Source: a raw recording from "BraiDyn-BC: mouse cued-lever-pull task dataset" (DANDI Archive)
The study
The collection links wide-field calcium imaging of the mouse dorsal cortex to behaviour over 15 sessions of learning to pull a lever for water. The same mice were also imaged at rest and, after training, under anaesthesia during sensory stimulation.

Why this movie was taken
It is one of the sensory-stimulation recordings, not chosen for what it shows, and may be uneventful. Head-fixed female mouse VG1-GC#87 (VGluT1-Cre::Ai162, 114 days old) expresses GCaMP6s in excitatory neurons and is imaged through the intact skull; the signal is population activity, not single cells. Olfactory bulbs at top, visual cortex at bottom, left hemisphere on the left. Left panel: blue-excited fluorescence, fixed contrast. Right panel: blue dF/F minus violet dF/F, against each pixel's 25th percentile in the clip, from -5.0% (black) to +19.5% (white); some blood-flow signal remains on vessels. Each frame averages 9 raw frames (about 0.3 s); 199 frames, 0 to 59.4 s of an excerpt from a longer recording. Spatial scale not recorded; no behavioural video. Stimuli, 1 s each: white noise from 3.8 and 30.5 s; right whisker pad stimulation from 13.7 and 40.9 s; flashing light to the left eye from 22.0 and 51.2 s.

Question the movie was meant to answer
Does cortical activity change around each type of stimulus, where and in which hemisphere, and what activity occurs between stimuli?

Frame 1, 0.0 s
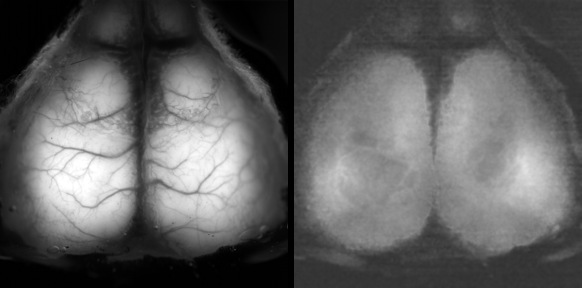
The system is the dorsal cortex of both hemispheres, with the olfactory bulbs in front and visual cortex behind. Excitatory neurons carry GCaMP6s, which brightens as spiking and synaptic input raise intracellular calcium, so each region reports the summed activity of many cell bodies, dendrites and axons. Haemoglobin absorbs light, which makes the surface veins and the midline sinus stand out dark in raw fluorescence.

Sensory input reaches cortex through the thalamus and is largely crossed for whisker and visual pathways. The right whisker pad should therefore drive left barrel cortex and the left eye mainly right visual cortex, while noise should engage auditory cortex of both sides, at the lateral edge of view. The experiment tests these routes, in this dataset under anaesthesia, when cortex often generates slow, widespread waves on its own.

No stimulus has been given yet, but cortex is already active: calcium signal in both hemispheres sits above its low-activity reference, strongest in posterolateral cortex, especially on the right, probably posterior barrel cortex and neighbouring temporal areas. More medial parietal cortex is less active. The bilateral pattern suggests a spontaneous event coordinated through callosal or thalamic connections, though one frame cannot show whether it is rising or fading. Faint vessel outlines are residual blood-flow signal.

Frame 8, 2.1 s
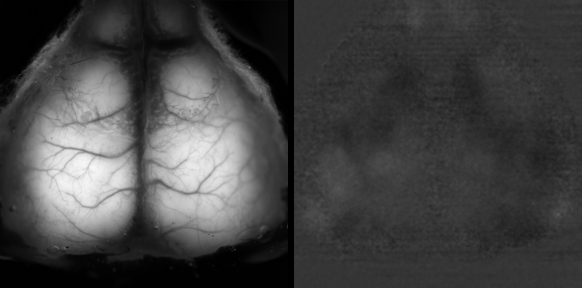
The cortex completes a spontaneous wave and falls nearly silent, all before the first stimulus. The event was still building at 0.0 s: by 0.3 to 0.6 s excitatory neurons brightened in posterolateral cortex and along a medial strip, probably cingulate, medial motor and retrosplenial areas, while anterolateral cortex dimmed. By 1.2 to 1.5 s the posterior and medial signal was falling as anterolateral frontal cortex, probably motor and neighbouring somatosensory areas, brightened modestly on both sides, so activity shifted rather than rising and fading everywhere together.

By 2.1 s most areas sit near their low-activity reference, and some somatosensory and medial frontal areas slightly below it. Such waves are typical of anaesthetised cortex, where recurrent excitation drives a shared active state that ends in widespread silence. The near mirror symmetry again fits callosal or thalamic coupling. GCaMP6s decays slowly, so spiking probably stopped before the signal finished fading.

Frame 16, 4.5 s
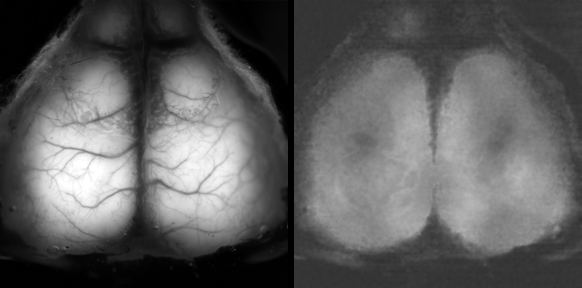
The cortex swings from its deepest silence so far into a near-global active state around the onset of the noise. Calcium signal kept falling until about 3.3 s, lowest in frontal cortex, so the 2.1 s state was not yet the floor: the reference is only a low percentile, and neurons were probably still falling silent or clearing calcium.

At 3.6 s frontal and medial cortex recovers slightly, then by 4.2 s excitatory neurons are active across both hemispheres. The signal rises further by 4.5 s, strongest in right posterolateral cortex. A central somatosensory patch on each side lags, as does right posterior visual cortex, which partly catches up by 4.5 s.

The noise, on from 3.8 s, may have triggered this wave through auditory thalamus and arousal pathways, since stimuli can ignite active states in anaesthetised cortex. However, the rise is not confined to auditory cortex, and the slight lift at 3.6 s leaves a spontaneous wave possible. The 30.5 s repeat will help separate these.

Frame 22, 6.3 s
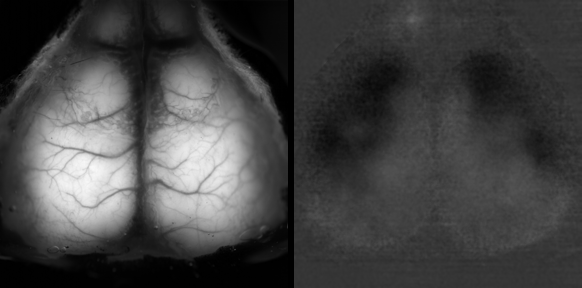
The cortex carries this wave to its peak and then shuts down from front to back. By 4.8 to 5.1 s, excitatory neurons are most active along the medial strip, probably cingulate, medial motor and retrosplenial cortex, and in posterior cortex, while anterolateral frontal and somatosensory areas are already dimming. After 5.1 s the whole active zone fades, and by 6.3 s frontal and lateral patches on both sides lie well below reference, with posterior cortex still near it.

The medial and posterior concentration with anterolateral dimming resembles the first wave, but anterolateral cortex does not brighten again here. This shared pattern favours an intrinsic network state over a simple auditory response: the noise may have set its timing, but no separate auditory focus stands out. The decline follows the noise's end at 4.8 s, though adaptation and inhibition could end the wave unaided. The dark patches probably reflect silenced neurons, possibly exaggerated by uncorrected delayed blood flow.

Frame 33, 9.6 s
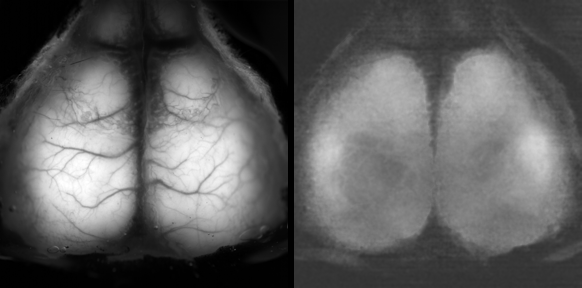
The cortex generates two near-global active states in about three seconds with no stimulus present. The first begins by 6.9 s in anterolateral frontal cortex of both hemispheres, while posterior cortex is still dropping to or below reference. The areas that shut down first are thus the first to reactivate, as expected if their neurons had longest to recover from adaptation. By 7.5 s excitatory neurons are active almost everywhere, most strongly in lateral and posterolateral cortex; the signal then fades to near reference by 8.4 s, lingering longest posterolaterally on the right.

The second wave starts differently: by 9.0 s it is strongest in posterolateral cortex on both sides, with weaker frontomedial activity, and by 9.6 s it fills both hemispheres. A central somatosensory-parietal zone is weaker in both waves. Variable origins with a shared bilateral pattern suggest recurrent, coupled networks that can ignite from several sites. Because such waves arise unprompted, the case that noise triggered the 4.2 s wave is weaker.

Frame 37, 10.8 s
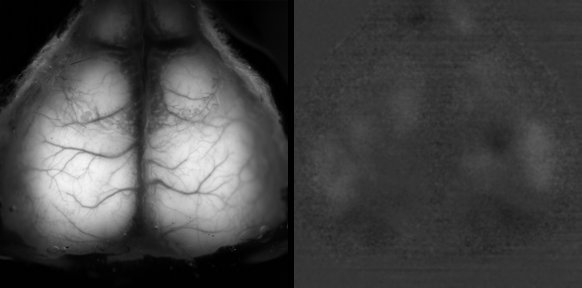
The second unprompted wave ends here, and cortex returns to near its low-activity reference within about 1.2 s, with no stimulus present. Excitatory neurons dim across both hemispheres together after 9.6 s, fastest between 9.9 and 10.2 s and then progressively more slowly. Because GCaMP6s clears slowly, most spiking probably stopped near the start of this fade.

The shutdown does not run front to back, as it did around 6 s: frontal cortex still outshines posterior cortex at 10.2 s, and visual areas are slightly below reference by 10.8 s. Wave termination therefore has no fixed direction. Right lateral cortex holds signal longest, as in the previous wave, beside a small somatosensory patch that falls below reference. Weaker residues, in left posterolateral and left medial frontal cortex, are not exact mirror images, so local circuits probably leave the active state at different times even when coupled.

The right olfactory bulb, which had gained about 2% during the wave, keeps that small signal while cortex fades and the left bulb slips to slightly below reference. This may be independent bulbar activity or residual blood flow.

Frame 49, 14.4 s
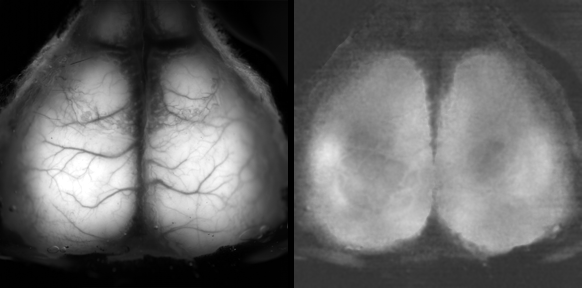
The cortex falls silent, runs one more unprompted wave, then ignites again as the right whiskers are stimulated. By 11.4 s both hemispheres lie well below reference; at 12.0 s anterolateral frontal cortex reactivates first on both sides while posterior cortex stays silent. Frontal cortex had outlasted visual cortex in the last shutdown, so this weakens my idea that longer recovery decides where waves start; frontal excitability or input may matter more. Activity is near-global by 12.6 s, then shrinks toward medial and posterior cortex.

As that wave fades, from 13.2 to 13.5 s, small foci persist in left somatosensory cortex without matching right foci. They are already there as whisker stimulation starts at 13.7 s and hardly change at 13.8 s, so they are a local remnant of the wave rather than a whisker response. By 14.1 to 14.4 s excitatory neurons are strongly active in both hemispheres, most in left lateral cortex, probably barrel and neighbouring somatosensory areas. Earlier waves often favoured the right, so this bias fits crossed thalamic input triggering or adding to a wave. However, the left lateral site was also active at 12.6 s and already outlasted its partner before stimulation, so the 40.9 s repeat is needed.

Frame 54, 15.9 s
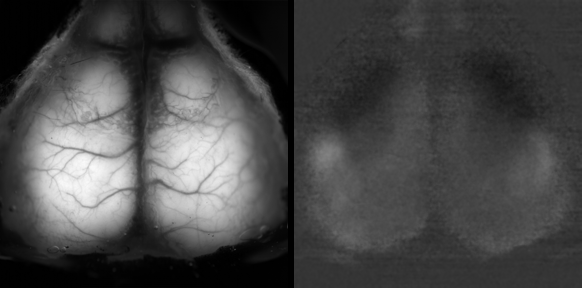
The whisker-timed wave peaks and then shuts down, but a compact site in left lateral cortex stays more active than its surroundings. At 14.7 s, as stimulation ends, excitatory neurons are most active here, at the top of the display range; by 15.0 s most of cortex is dimming while this focus stays near that ceiling. Its contrast with the broader, weaker right lateral zone strengthens the case for crossed thalamic input to barrel or neighbouring secondary somatosensory cortex, added to a global wave. Strong local calcium influx followed by slow GCaMP6s decay could explain its persistence without continued spiking.

Elsewhere, anterolateral frontal cortex leaves the active state first, falling below reference on both sides by 15.9 s, while medial and posterior cortex fade later. This repeats the front-to-back shutdown near 6 s, probably reflecting regional differences in adaptation or inhibition. The right lateral zone also outlasts its surroundings, possibly through callosal drive or the wave's usual lateral bias.

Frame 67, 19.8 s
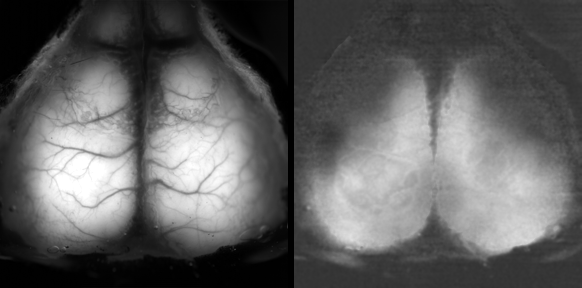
The cortex alternates between anterolateral and medial-posterior activity with no stimulus present, then builds a strong wave. By 16.5 s, anterolateral frontal and somatosensory neurons, silent at 15.9 s, are moderately active on both sides, while medial and posterior cortex falls toward or below reference. This activity spreads back laterally by 17.1 s but subsides by 18.0 s without becoming global, so frontal activation alone does not guarantee a cortex-wide wave.

During the deep silence at 18.0 s, paired parietal foci, probably trunk somatosensory or posterior parietal cortex, stand out from their surroundings, more clearly on the left. They strengthen at 18.6 s as frontal cortex reactivates and visual cortex stays low, suggesting ignition from several sites. By 19.2 to 19.8 s, medial and posterior cortex is strongly active and anterolateral cortex has faded.

The whisker-timed left lateral site lost its excess signal by 17.1 s and joins the new wave less strongly than its right counterpart, at about 4% against 8% dF/F at 19.8 s. Just in front of it a small lateral patch stays near reference. Local adaptation, inhibition or residual blood-flow signal could explain this weakness.

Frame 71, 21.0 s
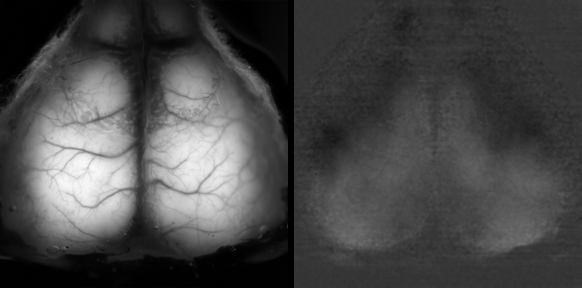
The cortex makes one last frontal recruitment and then shuts down, with no stimulus present. At 20.1 s anterolateral frontal neurons, faint at 19.8 s, become moderately active on both sides, as retrosplenial and medial visual cortex begin to dim. This rebound resembles the late frontal activity of the first wave and of 16.5 s, suggesting that activity often passes between these two territories, but it is fading by 20.4 s and nearly gone by 20.7 s.

All regions then decline together, and by 21.0 s anterolateral cortex is below reference while posterolateral cortex on both sides keeps the most signal, probably from stronger earlier calcium influx or later spiking. The darkest spot is a left lateral patch just in front of the whisker-timed site, not the site itself, which sits near reference and only slightly below its right counterpart. A shallower dark patch mirrors it on the right, so whisker-specific adaptation is unlikely to explain it; regional silencing or residual blood flow could contribute.

The left olfactory bulb dims slightly from 20.4 s, of uncertain origin. Visual cortex is thus approaching quiet a second before the flash, although another spontaneous wave could still coincide with it.

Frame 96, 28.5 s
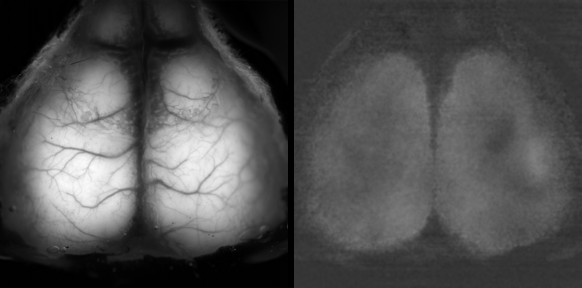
The left-eye flash is followed by a clear response in right visual cortex, on top of the ongoing waves. The flash did not start the wave under way: anterolateral neurons were already active on both sides at 21.3 to 21.6 s, and by 22.2 s, barely after flash onset, activity is near-global with right lateral rather than visual cortex strongest. From 22.5 s right visual cortex exceeds left, and this excess grows as the wave fades, from about 2% to 11% dF/F by 24.6 s, when most of cortex is deeply silent and left visual cortex is only weakly active.

This contrast fits crossed retina-thalamus-cortex input, with the weaker left signal possibly from uncrossed, callosal or stray-light input. Growth well after the flash ended argues against light leak and suggests late thalamocortical or recurrent firing, beyond GCaMP6s decay.

Unprompted cycling then resumes. Anterolateral cortex reactivates on both sides from 24.9 s, a moderate near-global wave follows at 25.5 s, and activity passes to medial and posterior cortex by 26.1 s. After a lull at 27.0 s the next wave starts in paired frontal and lateral foci at 27.3 s, peaks near 27.9 s with right lateral cortex again strongest, and is already fading at 28.5 s.

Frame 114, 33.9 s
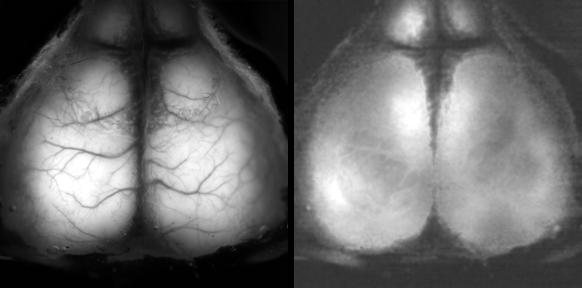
The cortex falls silent just before the repeated noise, then enters a stronger, longer active period. At 28.8 to 29.4 s a compact left lateral site, matching the whisker-timed one, stays active as its right counterpart fades, with no whisker stimulus. A left bias here can therefore arise on its own. Anterolateral bands are active on both sides at 29.4 s, and by 30.3 s nearly all areas are silent. At 30.9 s, within about 0.7 s of noise onset, the first activity is a paired parietal zone with small foci at both posterolateral margins, possibly auditory cortex. Medial parietal, retrosplenial and visual cortex follow by 31.2 s, and by 32.1 s the wave is near-global.

Both noises thus preceded a wave out of silence, and this one lacks the common anterolateral start, which modestly strengthens the case for triggering; similar unprompted waves keep it unproven.

Anterolateral cortex dims by 33.0 s while medial frontal and posterolateral cortex stay active, and by 33.9 s, well after the noise, most areas re-ignite, strongest on the left, with right visual cortex lagging. The left olfactory bulb brightens from about 31 s, the right later and less, and both stay active through the cortical dip. This suggests partly independent bulbar drive, perhaps breathing or arousal, though stronger vessel outlines show blood flow contributes.

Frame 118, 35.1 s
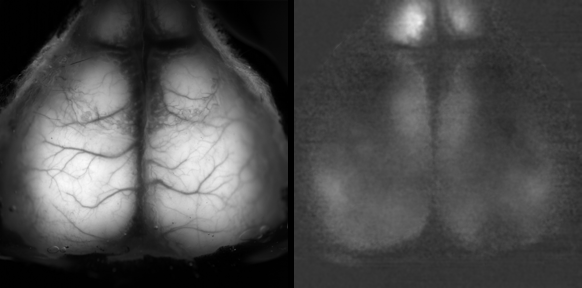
The cortex ends the re-ignited wave in an orderly shutdown, while the olfactory bulbs stay active. The wave holds through 34.2 s, with left medial frontal neurons, probably medial motor or cingulate, still strongly active as anterolateral cortex already dims on both sides. All regions then fade steeply between 34.2 and 34.8 s, and by 35.1 s anterolateral cortex is near or slightly below reference. The medial frontal strips and paired posterolateral sites keep the most signal, so shutdown again starts anterolaterally but spares medial frontal cortex; "front to back" in earlier notes was too simple. The left bias largely evens out in frontal and lateral cortex, suggesting a stronger left peak rather than separate left-sided drive, but visual cortex still carries more signal on the left at 35.1 s because the right took little part in the re-ignition.

Both bulbs remain bright, the left more so, even as vessel outlines fade with the cortex. The left bulb's fluorescence before blood-flow correction is also about 10% up, whereas extra blood would darken it. This strengthens the case for bulbar activity independent of cortical waves, possibly airflow-driven sensory input; blood flow can have exaggerated the corrected signal but not produced the brightening.

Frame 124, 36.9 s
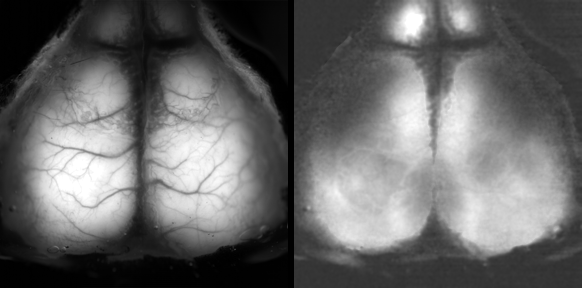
The cortex launches another strong wave with no stimulus present, after only a brief lull at 35.4 s. By 35.7 s excitatory neurons are active in frontal, medial and posteromedial visual cortex, forming a ring around a large silent somatosensory-parietal zone on each side. This zone fills in over about 0.9 s, the right lateral part before the left, where a compact site, probably near the whisker-timed one, is still dark at 36.3 s. Activity therefore appears to invade somatosensory cortex from surrounding areas, though a later local ignition would look similar. A stronger refractory state or weaker recurrent drive there could explain the delay.

By 36.9 s anterolateral cortex has already dimmed while medial frontal and posterior cortex still brighten, repeating the familiar handover. A midline posterior zone, probably retrosplenial, stays weaker than its neighbours, so retrosplenial cortex is not a core of this wave as I suggested for earlier ones. The left bulb strengthens again, so its independence from cortex is not absolute, or blood flow contributes.

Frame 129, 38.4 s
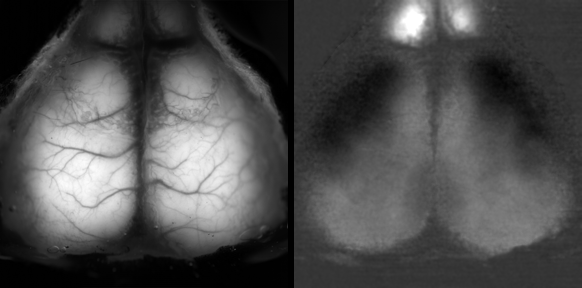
The cortex peaks and then shuts down, with no stimulus present. At 37.2 s excitatory neurons are most active in the medial frontal strips and in posterior cortex, including visual areas on both sides, while anterolateral frontal cortex is already quiet. All of cortex then fades, fastest after 37.5 s. By 38.4 s anterolateral bands on both sides are deeply below reference, and medial and posterior cortex keeps a modest signal, at least partly slow GCaMP6s decay.

Anterolateral cortex thus falls silent well before its neighbours, as in most earlier shutdowns. This may reflect stronger inhibition or adaptation there, or loss of recurrent drive.

A sharply bounded midline zone, probably retrosplenial, stays weaker than its surroundings through peak and decay. Such a stable edge suggests an areal border, with this region only partly recruited, rather than a delay in wave arrival.

Both bulbs stay bright, the left most, as cortex fades, again favouring largely separate bulbar drive. Their fluorescence before blood-flow correction is raised too, by about 14% in the left and 11% in the right, so blood flow is unlikely to be the source.

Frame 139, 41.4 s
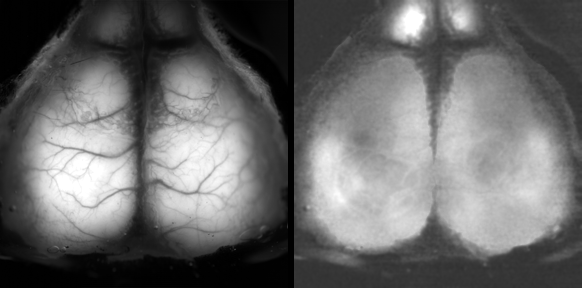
The cortex is already in an unprompted wave when the right whiskers are stimulated, and left lateral cortex then becomes the strongest site. Anterolateral cortex leaves its deep silence by 39.3 s, when nearly all areas are quiet, and by 39.9 s both hemispheres are active, right lateral cortex most and visual cortex lagging. By 40.8 s activity has moved to medial and posterior cortex as anterolateral neurons dim, and the two lateral zones have become nearly equal.

At 41.4 s, about 0.5 s after whisker onset, a curved left lateral zone, probably barrel and neighbouring somatosensory cortex, outshines its right counterpart moderately, at about 18% against 16% dF/F where each is brightest. This fits crossed thalamic drive added to a wave it did not start, but a left bias of this size has also appeared without stimulation, so this moment alone is not proof. Right lateral and anterolateral cortex also brighten, through callosal or sensorimotor spread, or a spontaneous rebound.

The midline retrosplenial zone, still weak at 40.8 s, nearly matches its neighbours, so its partial recruitment is not fixed, as I implied. The bulbs stay bright throughout the cortical silence, supporting their independence.

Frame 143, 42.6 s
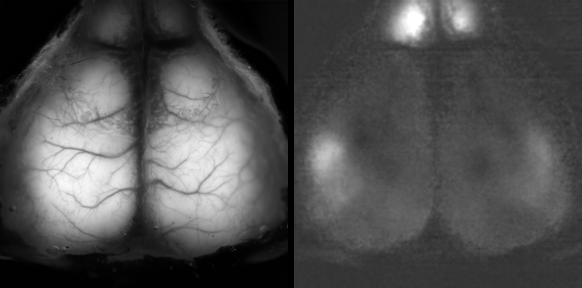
The right-whisker response peaks in left lateral cortex and outlasts the wave it was added to. From 41.4 to 41.7 s excitatory neurons brighten across the left lateral zone, its anterolateral core reaching the display ceiling, while medial and visual cortex already begin to dim. The left excess over the right then grows to about 7% dF/F by 42.3 s, the largest so far in the movie. A growing local signal within a fading wave supports whisker drive through crossed thalamic input.

Within this zone the strongest signal shifts from a posteromedial strip at 41.4 s to a compact anterolateral site from 41.7 s, which still stands out at 42.6 s, about 0.7 s after stimulation ends. Spread from primary barrel cortex to secondary somatosensory cortex is possible, but such a relay takes far less than one 0.3 s frame, so longer firing or slower calcium decay at the compact site is likelier.

Right lateral cortex responds more weakly and fades sooner, which fits callosal spread but does not exclude an unrelated rebound. Elsewhere cortex falls together toward reference, lowest in paired central somatosensory patches, while the bulbs stay bright.

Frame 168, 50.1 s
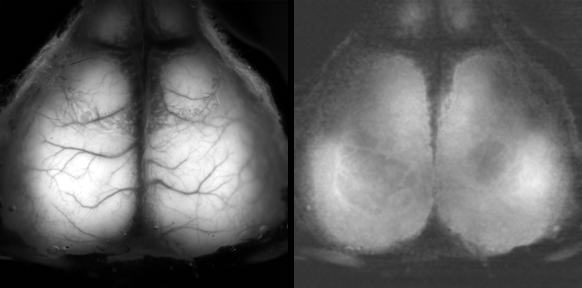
The cortex keeps cycling without a stimulus, but the recently driven left whisker area recovers abnormally. After near-silence at 43.8 to 44.1 s, anterolateral neurons activate on both sides by 45.0 s while visual cortex stays below reference, and a moderate, near-global state peaks at 45.6 s and is fading by 46.2 s. Within it, a left somatosensory patch stays dark with no right counterpart, carrying about half the right-side signal at 45.6 s, and it is the darkest part of left lateral cortex as the silence deepens at 47.4 to 47.7 s. It overlaps the posteromedial part of the whisker response, probably barrel cortex. This favours adaptation of the driven area, though delayed local blood flow could darken the same patch.

Both hemispheres then sink to the deepest silence so far, at the display floor by 48.6 s. The next wave starts differently: at 48.9 s anterolateral cortex is deeply silent while weak medial, parietal and posterolateral activity appears. By 50.1 s medial and posterolateral neurons are strongly active, including the left whisker area, so its depression was transient. This wave precedes the flash by about a second.

Both bulbs dim by 47.7 s and stay weak as cortex re-ignites, further supporting separate bulbar drive.

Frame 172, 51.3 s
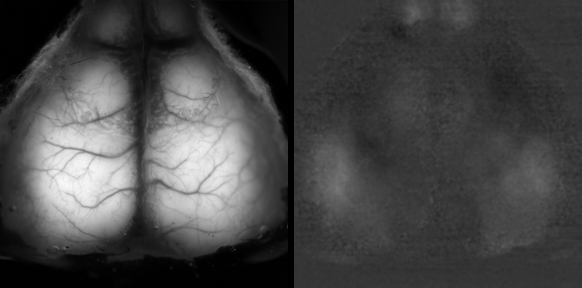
The cortex brings this unprompted wave to its peak and shuts it down just as the second flash begins. At 50.4 s excitatory neurons are most active in posterolateral cortex on both sides, and activity extends modestly into anterolateral frontal cortex. All regions then fade within about 0.9 s. By 51.3 s frontal and medial areas are near or below reference, while paired posterolateral sites keep the most signal, probably from stronger earlier calcium influx.

The left whisker area thus took full part in the wave, but a somatosensory band just medial to its active site falls below reference without an equally dark right counterpart, so some local asymmetry persists.

Visual cortex fades almost equally in the two hemispheres, with no right-sided excess at 51.0 s and none that is clear at 51.3 s, so no visual response has yet emerged. The quiet, balanced surroundings should make any later one easier to recognise. The bulbs, modestly active, again outlast the cortical shutdown.

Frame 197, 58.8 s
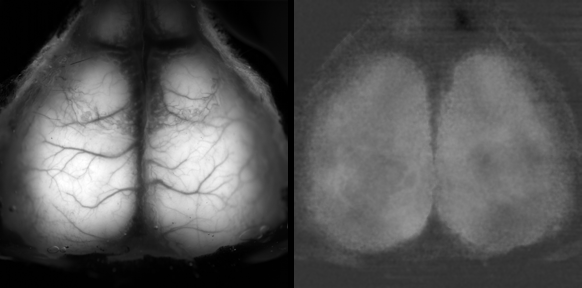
The second left-eye flash drives right visual cortex before the next wave reaches it. By 51.6 s right visual cortex is at about 5% dF/F while left visual cortex is at reference and most of cortex is quiet. Anterolateral activity follows on both sides at 51.9 s, left visual cortex joins only by 52.5 s, and right visual cortex peaks near 18% at 53.4 s against about 12% on the left, as anterolateral cortex falls silent. The repeat makes crossed thalamic drive convincing; growth beyond the flash's end again suggests late recurrent firing, with the wave adding to it. Whether the flash triggered that wave is open, because it rose anterolaterally, as many unprompted waves do, rather than spreading out from visual cortex.

At 54.3 s lateral somatosensory sites on both sides are the darkest areas, and a right visual residue lasts to 55.2 s. Anterolateral bands strengthen by 56.4 s as visual cortex falls silent, and a near-global wave peaks at 57.0 s. In it right lateral and right visual cortex are both weaker than the left, and part of this deficit remains in the new rise at 58.8 s. Visual adaptation after strong drive could contribute, but not alone, since lateral cortex shares the deficit; delayed blood flow is possible. The right bulb is slightly below reference.

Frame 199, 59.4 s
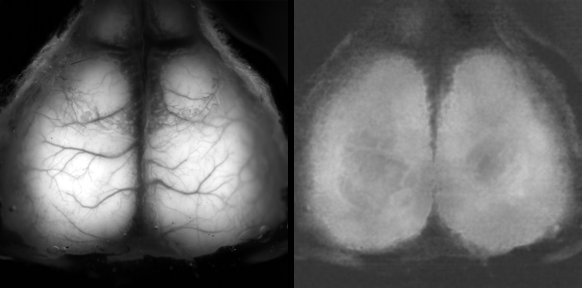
The cortex builds this unprompted wave toward a fuller global state, and the clip ends before any shutdown. Excitatory neurons brighten in both hemispheres, mostly between 58.8 and 59.1 s and more slowly to 59.4 s, with frontal, medial, lateral and posterior areas all active. Anterolateral cortex has just stopped rising and dips very slightly at 59.4 s while medial, lateral and visual cortex still gain, perhaps the start of the usual handover.

Right visual cortex largely catches up, keeping only a faint deficit beside its lateral neighbours. Its weakness after the flash was thus probably delayed or reduced recruitment that recovers, as in the left whisker area.

Paired central somatosensory-parietal patches now lag most, compact on the right and broader on the left. Because they lie on both sides and lagged in several earlier waves, weaker recurrent drive or a longer refractory state is likelier than whisker adaptation alone. Vessel outlines crossing the left patch mean that blood flow may exaggerate its extent.

The right bulb's small dip has mostly gone by 59.1 s, so it was brief.

